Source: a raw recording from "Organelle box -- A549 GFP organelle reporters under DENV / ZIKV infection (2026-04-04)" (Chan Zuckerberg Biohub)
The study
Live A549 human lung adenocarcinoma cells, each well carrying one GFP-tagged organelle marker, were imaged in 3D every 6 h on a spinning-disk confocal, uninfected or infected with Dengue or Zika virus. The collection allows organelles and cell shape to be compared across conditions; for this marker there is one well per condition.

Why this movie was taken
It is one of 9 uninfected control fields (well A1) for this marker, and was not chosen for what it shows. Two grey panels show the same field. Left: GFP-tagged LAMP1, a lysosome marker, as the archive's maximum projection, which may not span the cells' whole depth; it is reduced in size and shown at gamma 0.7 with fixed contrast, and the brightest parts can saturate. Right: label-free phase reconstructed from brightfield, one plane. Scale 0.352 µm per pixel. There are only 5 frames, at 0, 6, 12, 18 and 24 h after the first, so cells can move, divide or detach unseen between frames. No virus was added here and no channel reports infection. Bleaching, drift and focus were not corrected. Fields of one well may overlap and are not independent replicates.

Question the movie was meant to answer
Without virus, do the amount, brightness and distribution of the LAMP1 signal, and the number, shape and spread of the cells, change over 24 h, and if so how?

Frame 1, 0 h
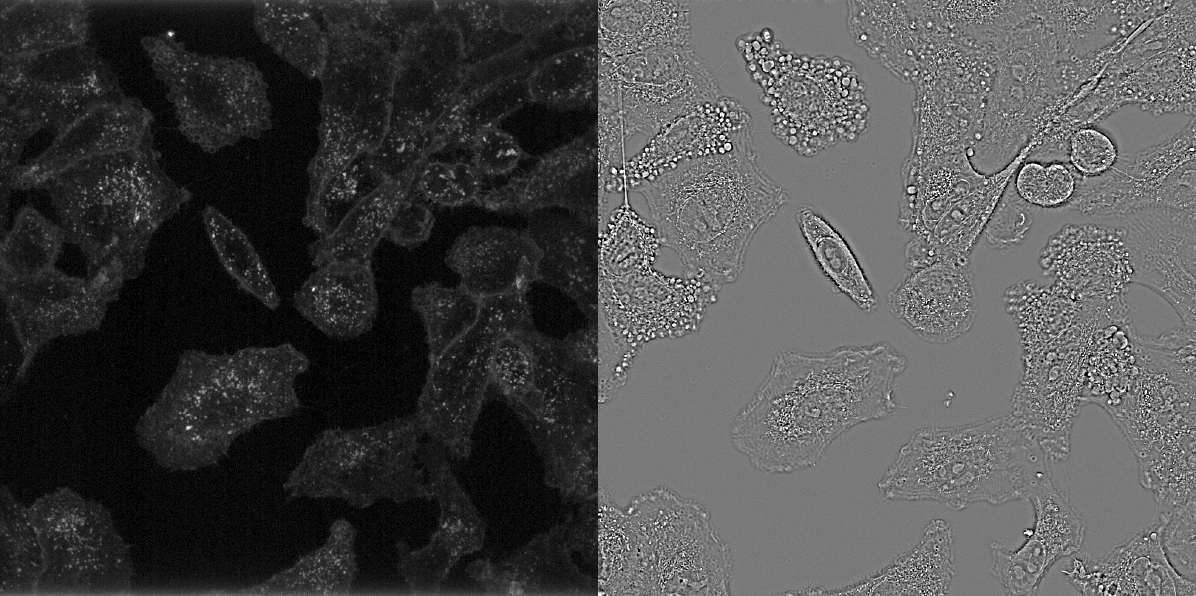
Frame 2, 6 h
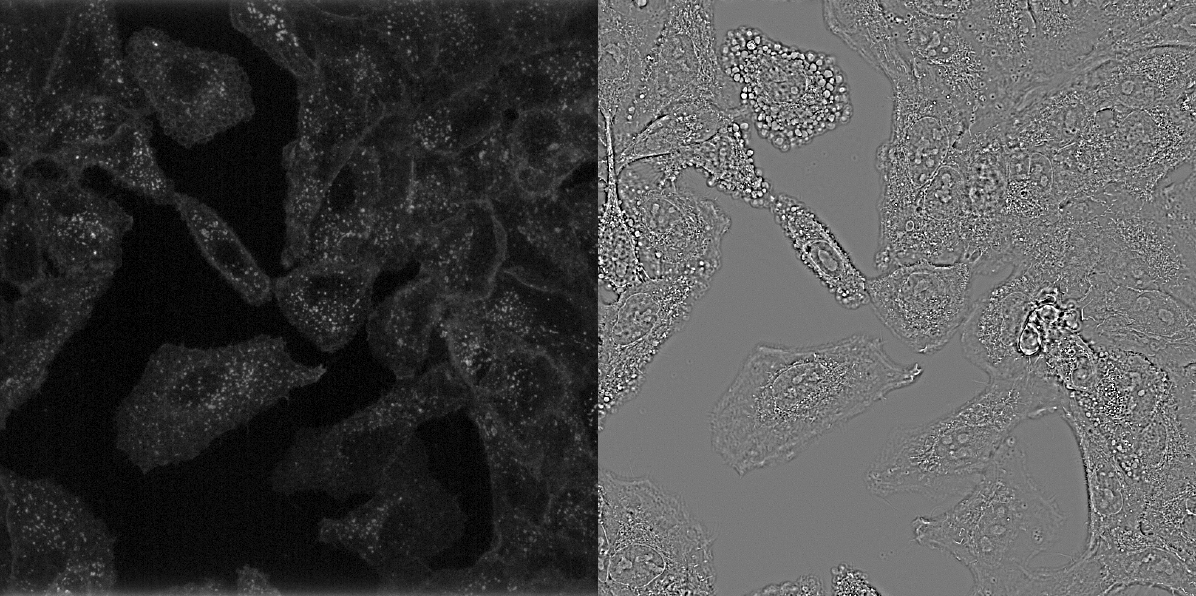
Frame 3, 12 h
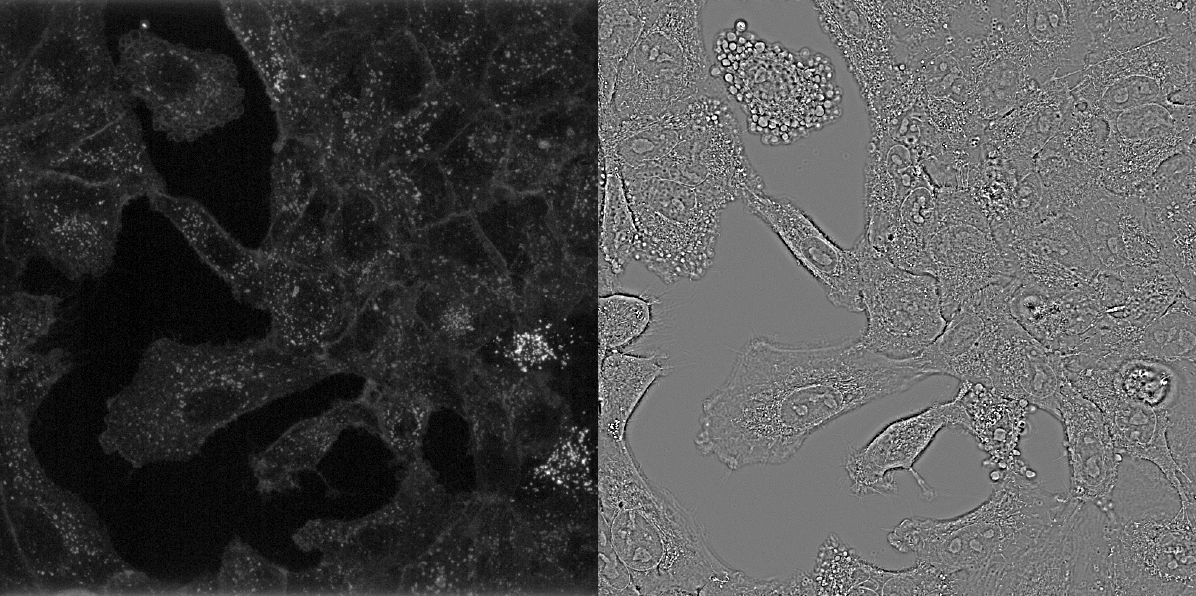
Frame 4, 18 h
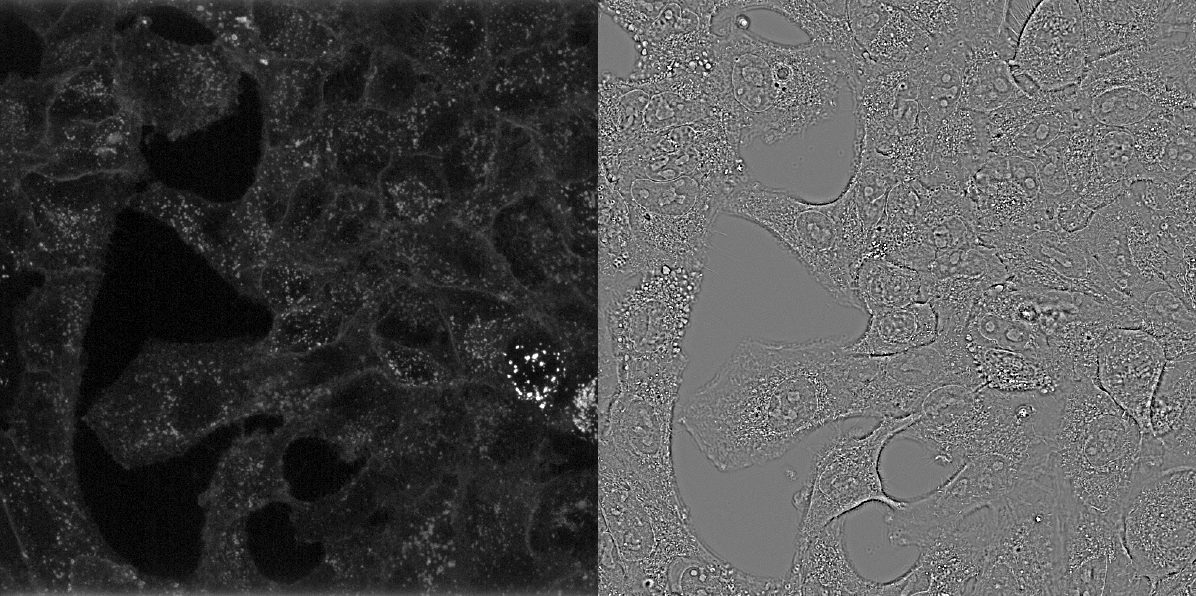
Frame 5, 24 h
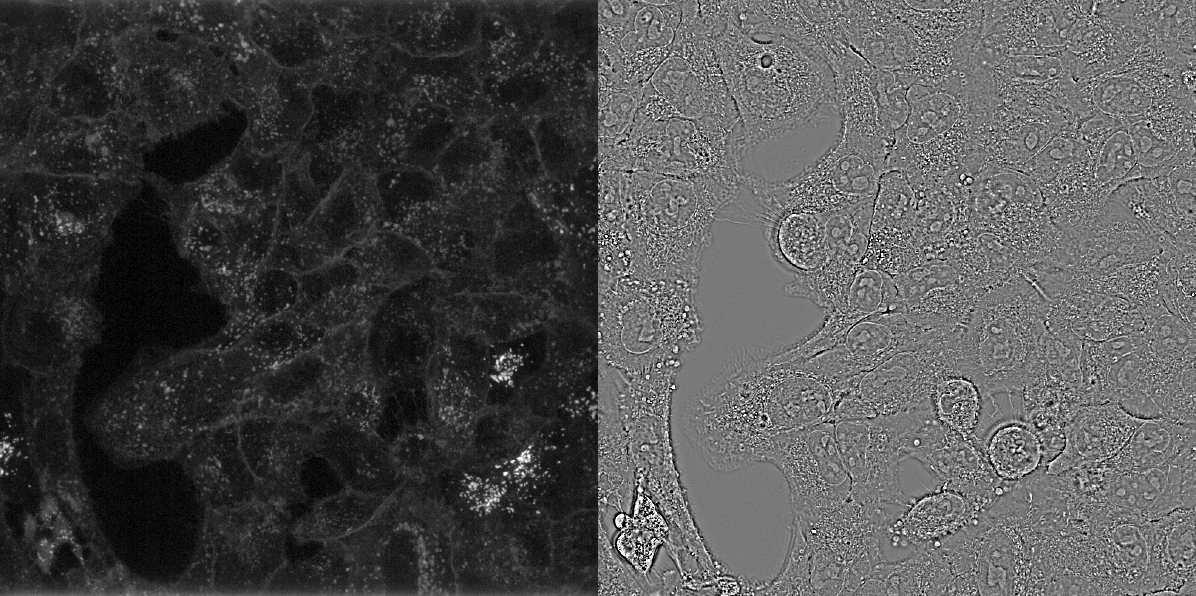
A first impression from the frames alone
A minority of cells hold very bright LAMP1-channel clusters but almost no surface haze. Seen: the clusters are far brighter than neighbouring lysosomes, yet the area around them is darker than ordinary cells although phase shows it covered by cells. If these cells simply expressed more GFP-LAMP1, surface and cytoplasmic haze should rise with the puncta. Inference: the split suggests either a distinct sorting state (LAMP1 held in lysosomes, little reaching the plasma membrane) or reporter-poor cells with autofluorescent, lipofuscin-like granules. Either would matter for using this marker as an infection baseline. None is seen in this field at 0 or 6 h, so the cells probably moved in or changed state.

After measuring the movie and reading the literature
A few cells have bright granules, dimmer surroundings
In lung cancer cells made to glow at their lysosomes, a few living cells carry granules several times brighter than their neighbours' while the rest of the cell tends to be somewhat dimmer; what the granules are, and when the difference arose, could not be tested.

What cannot be tested comes first: no unlabelled cells, spectra, LAMP1 stains, z-stacks or continuous tracks exist here, so the cause of these bright granules is unknown.

What is seen is narrower than the first reader wrote. From 12 h, a few cells on the right of this uninfected field hold packed granules, with complete clusters summing to about 180-295 against 6.5-55 in ordinary windows. They are not single bright pixels or a display effect: contrast is fixed and neighbours look ordinary.

The surrounding haze is usually low but not missing. Four of five hand-outlined examples across three movies, at most four lineages, fall in the lowest tenth of nearby cell-covered patches; the fifth is at 25%. Values are 28-34, against 40-52 in four ordinary rounded cells and 8-11 in empty gaps. Several windows over other clusters, including both members of the 24 h pair, have ordinary haze. Glare and overlapping neighbours could raise these values, and a projection missing part of the depth could lower others. A separate class is not established: two components are preferred in three of six movies and separate well only in ZIKV_8.

The pattern repeats in two of five other movies, both in infected wells and both at the first frame, hours after virus was added; none of four uninfected fields has a clear case at 0 h. Virus is not required, since the uninfected well shows such cells from 12 h. A pre-existing minority is my preferred reading, at about 60%. The view drifts by about 14 µm so that new area enters on the right, but drift alone does not explain the 12 h arrivals; migration or a change of state must add to it.

At least some of these cells are alive. One is rounded with chromosome-like bars, and one DENV_1 cell is followed by two facing bright cells. Their signals, 175 and 195 after 262, suggest rough sharing, but exceed the presumed mother by 1.4 times. One inferred division cannot establish inheritance.

Retention of a variant GFP-LAMP1 product is my first guess, with autofluorescent granules close behind. The nearest opened paper shows such granules in microglial lysosomes; another shows that LAMP1 surface levels can be shifted genetically. No source paper exists, and the record gives no tag position or clonality. The finding is a caution for bright-spot statistics with one well per condition, not evidence of a new sorting state.

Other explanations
1. Autofluorescent, lipofuscin-like granules in reporter-low cells (30%). For: low haze in 4 of 5 outlines; a weak reporter; lysosomal granules excited at 488 nm are documented in microglia (PMC8973892). Against: one presumed division and one rounded cell with chromosome-like bars, and no consistent phase-visible granule. Untested.
2. Distinct sorting state (12%). For: trafficking genes shift surface LAMP1 (PMC13193097). Against: surface LAMP1 not measured; haze only moderately lower, and ordinary over some clusters.
3. Simple higher expression (8%). For: haze is ordinary over several clusters, though glare and neighbours may explain that. Against: 4 of 5 outlines are low in haze with several-fold brighter puncta.
4. State acquired during filming (about 40% as the alternative on timing). For: absent at 0 and 6 h here and at 0 h in the other three uninfected fields. Against: present at first frame in A2 and A3.
5. Stray cells of another marker line (5%). Against: similar look in three wells; not excluded.
6. Dead cells or debris. Against: flat cells with nuclei; a rounded refractile body beside one 12 h cluster is offset from it.
7. Display, focus, projection. Fixed contrast and unaffected neighbours argue against display. A projection missing part of the cell depth could lower haze, and overlapping neighbours or glare could raise it; untested.

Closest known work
Nearest opened: PMC8973892 (opened in part), autofluorescent granules within CD68-positive microglial lysosomes, excited at 488 nm; granule-bearing lysosomes are larger. Same: bright lysosomal granules that can mislead green-channel imaging. Differs: brain cells, shown by spectra.
PMC13193097 (opened in part): Arl8b depletion raises surface LAMP1, variably across lines. Same: lysosome-surface balance. Differs: induced, opposite direction, not a spontaneous A549 minority.
PMC8909281 (opened in part): LAMP1 falls in mitotic U2OS cells. Differs: does not explain a bright mitotic cell.
PMC8836802 (not opened): asymmetric lysosome inheritance in neural stem cells; the one pair here is near-equal.
PMC11249248 (not opened): lipofuscin as a senescence marker.
Left as new: only the description of a few bright-granule, lower-haze cells in this A549 line. Nothing on mechanism is new. The reporter-heterogeneity search did not run, so the search is incomplete.

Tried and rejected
A first outline script gave no output and was rewritten. Round windows mix neighbours, glare and nuclei; their high-haze results are reported as evidence against. Two ordinary outlines (ZIKV_8 round, DENV_1 triangle) included empty area and were replaced by local patches. The >4 MAD list is not a cell count. A mother-daughter budget in the main field was dropped: clusters are saturated or edge-cut and cannot be matched over 6 h. Phase registration gave inconsistent shifts and was not used. The GFP registration gave exactly zero vertical shift, possibly pinned by the bright lower edge, so only the horizontal drift is used. Four other infected fields were not opened (five-movie limit).

